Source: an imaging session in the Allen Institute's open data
# Inhibitory cells of visual cortex in a mouse that quit its task and sprinted

Forty-five minutes into an hour of training, this mouse stopped working for water and began to sprint. Its detection rate fell from 80% to 9%, and its running speed reached 116 cm/s, more than twice its earlier maximum. Taken as a whole, the inhibitory neurons of its primary visual cortex barely registered either event. Their mean activity was the same at a sprint as at a trot, and they signalled the stimulus changes that the mouse now ignored as clearly as those it had reported.

Three plainer things did move them. Almost every cell lost activity when the mouse stood still. One of the four gratings on the screen held the population down, although its twin of the same orientation did much less. And when the gratings ended, a large group of superficial cells climbed far above its level of the preceding minutes.

## The cells and the task

Cortical inhibition comes from several families of neurons. Parvalbumin cells mainly inhibit the cell bodies of excitatory neurons, and somatostatin cells their dendrites. VIP cells mainly inhibit somatostatin cells, which inhibit them in return. Neurogliaform cells, common near the surface, spread a slower inhibition.

In this four-month-old male, all the families were targeted together with the calcium indicator jGCaMP8s, so no cell's family is known. The account covers 404 cells, imaged about 11 times a second in eight planes 42 to 284 µm deep, spanning layer 1 and layer 2/3. Cells seen in two planes count once. Activity is given as ΔF/F, the percentage change in fluorescence from a cell's baseline.

The mouse was head-fixed on a running disc, at an early stage of learning to detect changes. A static grating flashed for 250 ms, with 500 ms gaps. After a variable number of repeats it turned through a right angle, and a prompt lick earned water. There were four gratings: 0° and 180°, taken here by convention to be vertical, and 90° and 270°, horizontal.

While working, the mouse caught 102 of 128 changes, with a median delay of 0.38 s, and also licked at about one repeat in five. After drinking roughly a millilitre it caught only 7 of the remaining 79.

## Movement switches the population on, and sprinting adds nothing to the mean

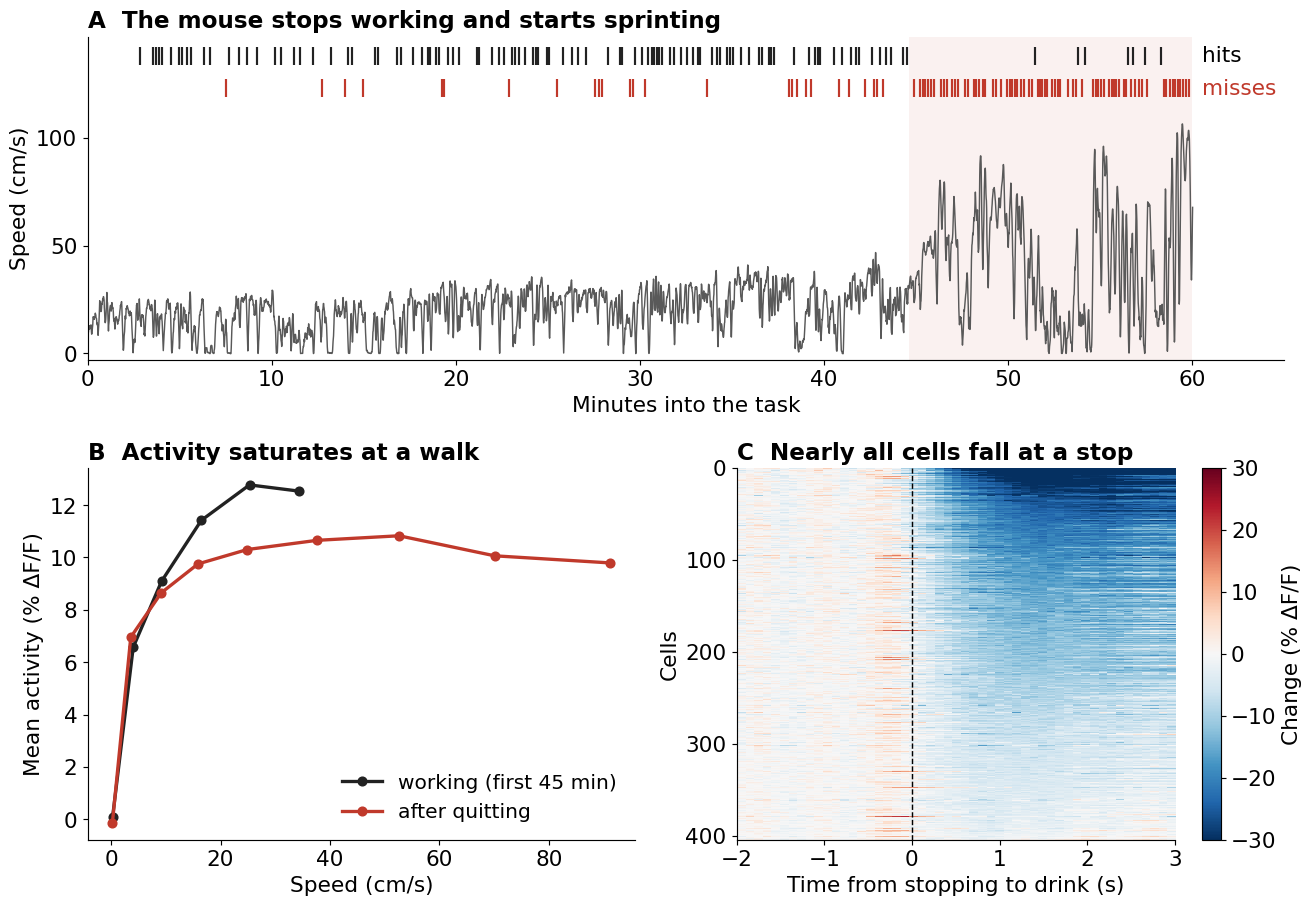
Running raised activity significantly in 382 of the 404 cells and lowered it significantly in none. The population mean went from about −1% ΔF/F in sustained rest to 12% on the move. A creep of 4 cm/s already produced about half of that rise, and the curve was nearly flat beyond 20 cm/s (panel B). In the last quarter hour, mean activity was 10.1% at about 21 cm/s and 10.0% at about 78 cm/s.

The flat average hides some redistribution. Sprinting raised about a fifth of the cells and lowered a quarter, and more than half of those raised lay in the two planes at 220 and 254 µm. At matched speeds, mean activity was lower after quitting than before, 10.4% against 12.6%. But most of that fall had happened some twenty minutes earlier, and the five minutes on either side of quitting differed by less than half a point.

Because this mouse ran most of the time (panel A) and halted to drink, its rewards were followed by a collapse of inhibitory activity. Averaged over 52 such halts, 403 of the 404 cells fell (panel C), and the fall was half complete about 0.3 s after the stop. Stillness accounts for this better than water does. Activity was about 9% when the mouse was running within four seconds of a reward, and 13% when it licked on the run. It was lowest, at −4%, when the mouse stood idle without licking. Stillness also cut the response of flash-driven cells to a third, from 4.6% to 1.4%.

Shifts of the brain in the focal plane should brighten some cells and dim others, so they are a poor explanation for so uniform an effect. It also survived full subtraction of the glow from surrounding axons and dendrites, although about 3% of cells then preferred rest.

Locomotion is known to raise activity in VIP, somatostatin and parvalbumin cells alike during visual stimulation (Pakan et al., 2016). The early saturation here suggests a state signal, perhaps acetylcholine together with stronger local excitation, that is almost fully on once the animal moves. Without a record of the pupil, movement cannot be separated from the arousal that goes with it. Some inhibitory subtypes are known to prefer quiet, synchronized rest (Bugeon et al., 2022). Their scarcity here may mean that this mouse, whose pauses were mostly brief drinks, seldom reached that state.

## Two cells in five climb between flashes

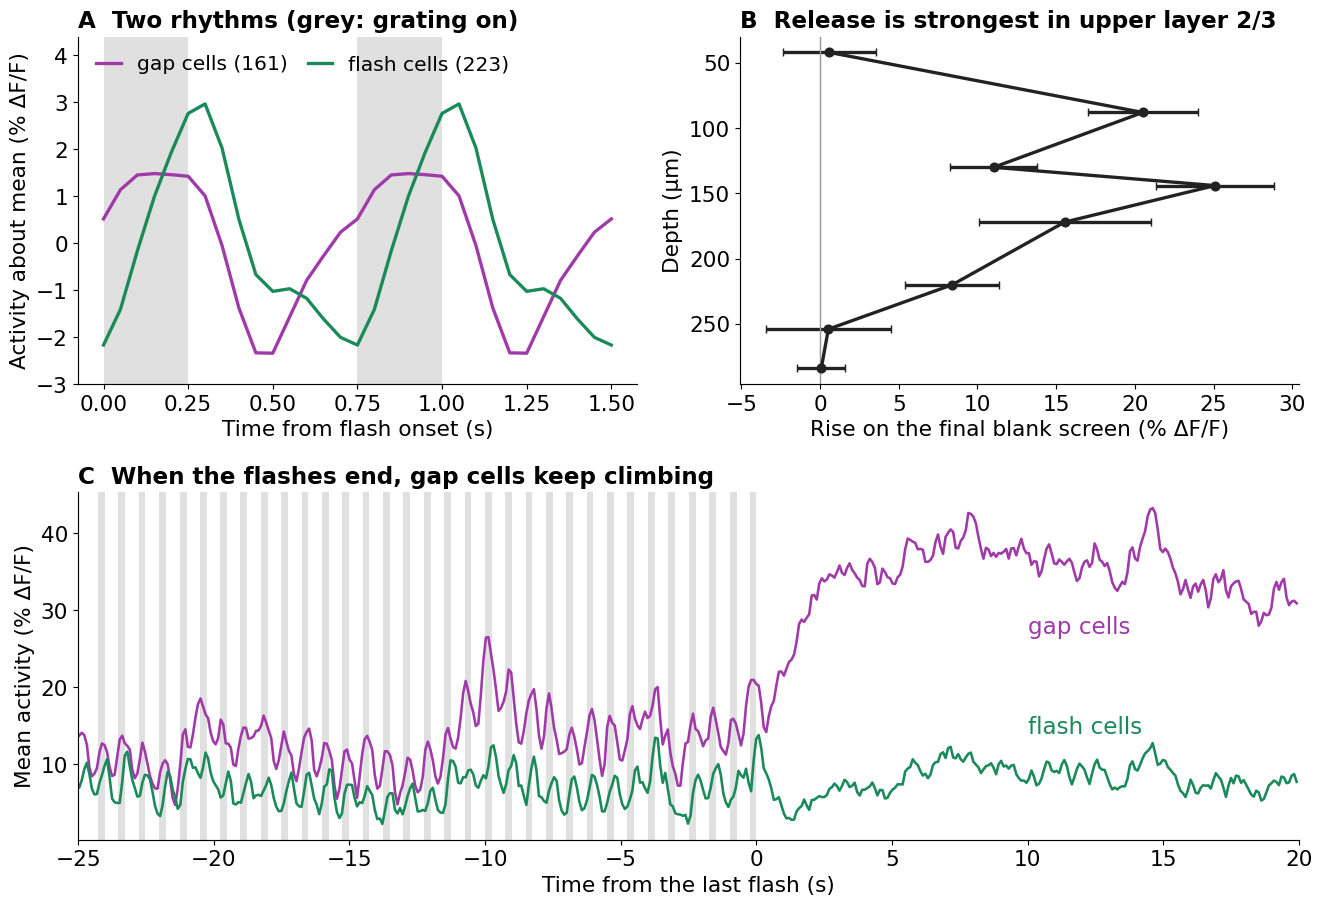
The average flash raised 301 cells and lowered 36. The gap between flashes separated the cells more usefully. In 161 cells (40%), called gap cells here, activity reached a trough about 200 ms after the grating vanished and then climbed until the next one came (panel A). Random timing produced at most five such cells. Another 223 (55%), called flash cells, rose with the grating and peaked just after it ended, with no significant climb in the gap.

The two groups are halves of a continuum, and about half of the gap cells rose further during the flash itself. But each cell held its place: the size of the climb correlated at 0.87 between the two halves of the hour. Gap cells made up 50% of the cells at 88 to 144 µm and 31% of those at 220 to 284 µm. The average flash response was twice as large in the deeper set.

A climb before a predictable stimulus looks like anticipation. Yet it did not depend on working for reward. At matched speeds it measured 2.2% ΔF/F before the mouse quit and 2.6% afterwards. It also persisted, at about half size, when the mouse stood still. It did take time to build, however: in the first five minutes of the task it was only about a fifth of its later size.

VIP cells in trained mice are known to ramp between familiar images and to be suppressed when the image arrives (Garrett et al., 2020). Many gap cells are therefore probably VIP cells, and many flash cells somatostatin or parvalbumin cells. If so, the ramp is already present at the grating stage of training.

## The end of the gratings releases the gap cells

The recording ran on for 20 seconds after the last flash, with the screen presumably blank and the mouse still sprinting. The gap cells began their usual climb, passed the moment when the next flash was due, and kept going for about three seconds (panel C above). They settled at 36% ΔF/F, against 13% during comparable sprints with the gratings on. Flash cells as a group hardly moved, from 8% to 9%.

A cell's small climb between flashes predicted its large rise on the blank screen, with a rank correlation of 0.54. The rise averaged 19 percentage points at 88 to 144 µm and was absent at 254 µm, although cells there responded strongly to running (panel B). It was also absent in the top and bottom planes, where signals were generally weak. With nothing to look at, the inhibitory population as a whole gave twice the signal that it had given during sprints in the task.

The simplest reading is that the flash train keeps gap cells suppressed, and each gap allows only the beginning of a recovery. No internal clock is needed. High-contrast gratings are known to push VIP cells below their spontaneous level while driving somatostatin cells (Millman et al., 2020), so inhibition from the flash cells is a plausible cause.

This release was a single event, however, and around minute 18 the gap cells had come close to the same level with the gratings on. The 20 blank seconds before the task agreed only in part. The cells were ordered similarly, with a rank correlation of 0.43. But gap cells were then only slightly above their early task level, 13% against 11%, and the main difference was that flash cells were quiet. The full release may require high arousal or, like the climb itself, build up with prolonged stimulation.

Without a stimulus, the cells kept a trace of their partnerships. Pairs that fluctuated together on the blank screens tended weakly to do so during the task as well. The two patterns correlated at 0.19, against 0.01 for shuffled cells and 0.47 for an equally short piece of the task itself. Similarity of flash responses did not predict these partnerships. But the two brief blank periods barely agreed with each other, at 0.04, so they cannot show what binds the cells.

## One horizontal grating quiets the population

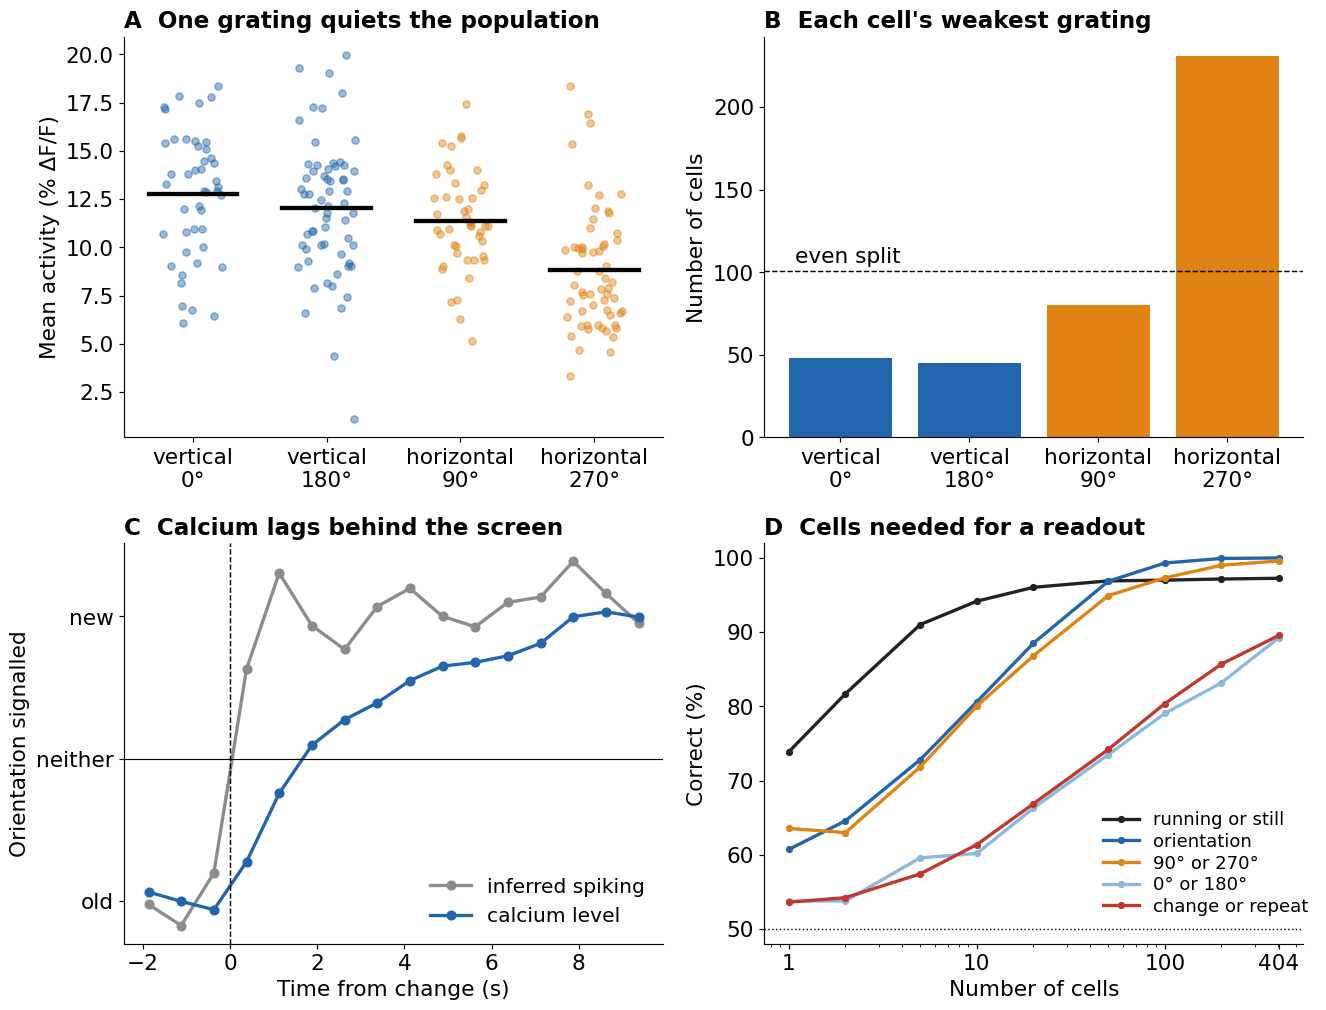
Inhibitory cells are often thought to pool their neighbours' preferences, so a large population might be expected to treat all gratings alike. This one did not. Once a grating had been repeating for several seconds, 214 cells were significantly more active under vertical stripes and 72 under horizontal ones.

Much of that imbalance came from one stimulus. During running, mean activity was 12.7% and 12.0% under the two vertical gratings, 11.4% under the 90° grating and 8.8% under the 270° grating (panel A, where each dot is one series of repeats). The 270° grating was the weakest of the four for 231 cells, or 57% (panel B).

The 90° and 270° gratings have the same orientation, and presumably differ only in where the light and dark bars fall. The task never asked the mouse to tell them apart. Nevertheless 240 cells distinguished them, 182 of these favouring 90°, and the typical difference was as large as that for orientation. Fewer than half as many distinguished the two vertical gratings. Preferences within the horizontal pair were also more stable, correlating at about 0.7 between the halves of the session, against about 0.3 for the vertical pair.

Running does not explain the vertical bias. The bias was present while the mouse worked, when it ran at 26 cm/s under both orientations. It appeared in both gap cells and flash cells, so it is unlikely to belong to one family.

One guess accounts for the contrast between the pairs. This patch of cortex, 400 µm wide, views a small part of the screen, and its cells may share a sensitivity to whether a light or a dark bar lies there. Head-fixed mice move their eyes mainly horizontally (Meyer et al., 2020). Such movements would shuffle vertical bars across the patch but leave horizontal bars in place. Eye position was not available to test this. If it is right, part of the apparent vertical preference reflects the accident of where the bars fell.

## The cells' calcium lags one to several seconds behind the screen

After a change, the population seemed to remember the previous grating. On the first new flash, the standing pattern of calcium still indicated the old orientation in 99% of changes. In cells that preferred vertical, the signal crossed to the new orientation after nearly two seconds and needed about eight to settle (panel C above). Their median time constant was 3.5 s, and the lag was present even when no reward followed. The smaller group that preferred horizontal was about four times faster, with a median time constant of 0.9 s.

A trace of the last stimulus would be useful in a task that demands comparison across a gap, but the lag need not be a memory held in firing. The small increment added by each flash switched at once, identifying the new orientation on 84% of first flashes. Spiking inferred from the fluorescence also switched within a flash or two, although that inference removes slow decay by design. And cells that were slow to follow the grating tended to be slow to follow running, with a rank correlation of 0.49.

The probable cause is that calcium, or the indicator's signal, accumulates over successive flashes in these cell bodies. A slow network contribution remains possible, since the vertical-preferring cells followed running much faster than they followed the grating, with a median time constant of one second.

## The change signal survives quitting

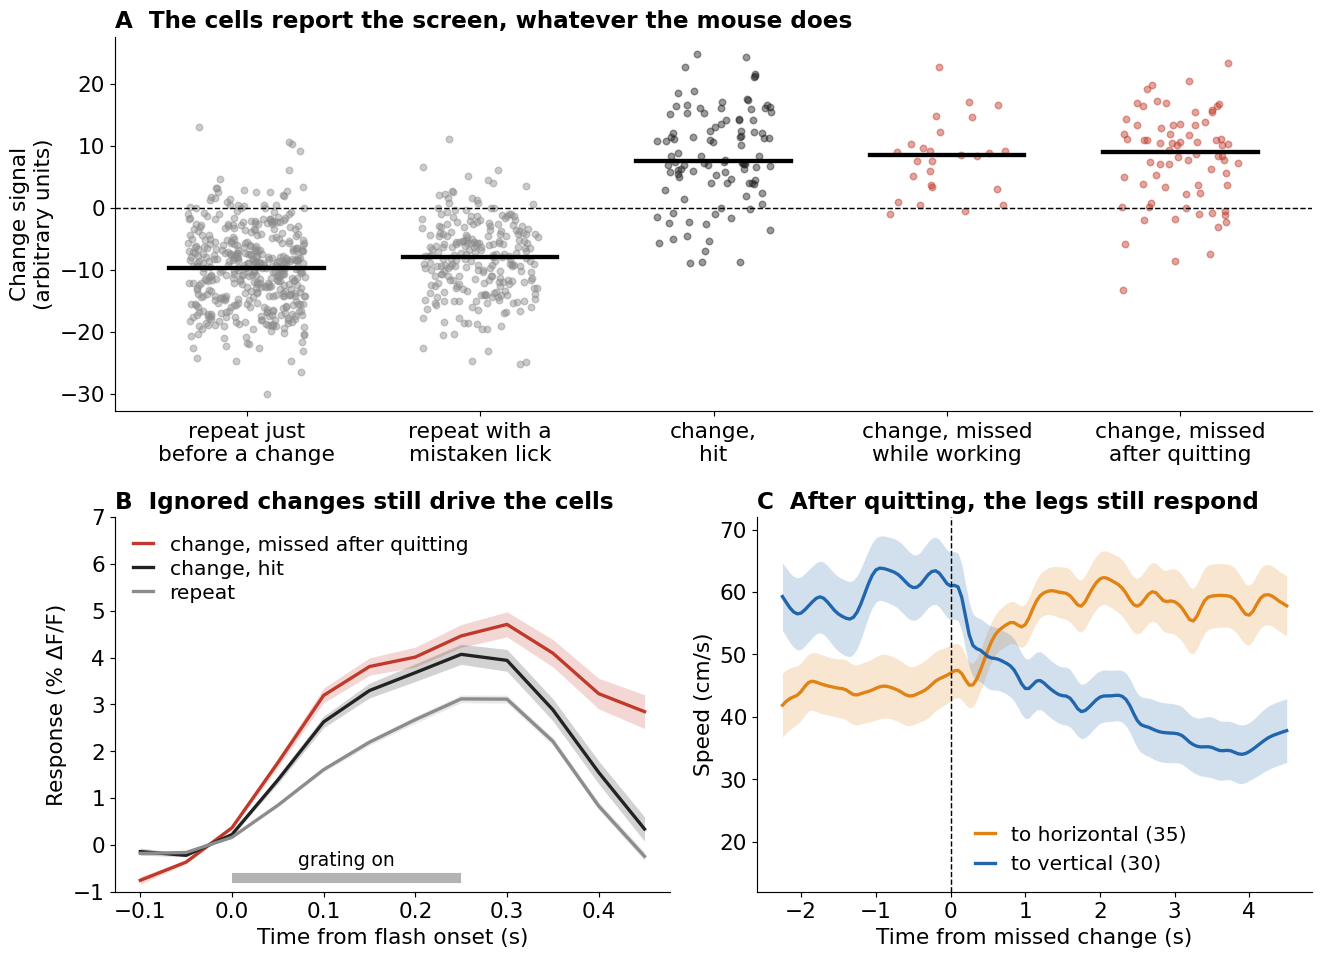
A changed grating evoked a population response 50% larger than a repeat did, 3.6% against 2.4% ΔF/F (panel B). The response grew significantly in 104 cells and shrank in about 20. About 100 ms after onset, before the mouse began to brake, the population already separated changes from repeats with 77% accuracy.

This signal followed the screen whatever the mouse did (panel A). A weighted sum of the cells' responses in the first 250 ms, tested on held-out trials, flagged 82% of the hits. It also flagged 24 of the 26 misses made while working, and 83% of the 72 misses after quitting. It flagged only 6% of the repeats just before a change, and 7% of 242 repeats at which the mouse licked by mistake. Weights learned only from the working period still caught 81% of the later misses.

The likely mechanism is adaptation: inputs tuned to the repeated grating weaken, and a new orientation recruits fresh ones. The surrounding mesh of inhibitory axons and dendrites carried the signal equally well, as expected of a widely shared input. Neither the mouse's misses nor its false alarms appear to originate in this signal.

The mouse's legs confirm that it still saw the gratings (panel C). After quitting, it slowed at 26 of 30 unanswered changes to vertical, on average from 60 to 38 cm/s. At 35 unanswered changes to horizontal it sped up, on average from 44 to 59 cm/s. Orientation was thus still steering behaviour after it had almost ceased to trigger licks. All seven late hits were also changes to vertical, so the slowing may be the start of an abandoned response. Another guess is that stationary vertical bars conflict with the visual flow expected during a sprint, whereas horizontal bars look the same at any forward speed.

## Five cells report movement, but a change takes hundreds

These signals differ greatly in how many cells it takes to read them (panel D of the gratings figure). On held-out data, where chance is 50%, one randomly chosen cell told running from rest with 74% accuracy, and five cells reached 91%. The orientation of a grating that had been repeating needed 20 cells for 89% and 50 cells for 97%. Telling the two horizontal gratings apart was almost as easy, at 87% with 20 cells.

Events within a single flash were far harder to read. Detecting a change took 100 cells for 80% and all 404 for 90%. Orientation read from one flash's increment reached only 79% with every cell, and even running, read that way, needed 100 cells for 79%. The easy readouts therefore rest on standing levels of calcium, and imaging noise weighs most on the brief ones. Movement shifts nearly every cell in the same direction for seconds, while a change adds a brief, small increment to about a quarter of them.

In this one mouse, then, the activity of superficial inhibitory cells was set mainly by whether the animal moved and by what was on the screen. The decision to stop answering left little mark on their mean activity or on their report of a change.

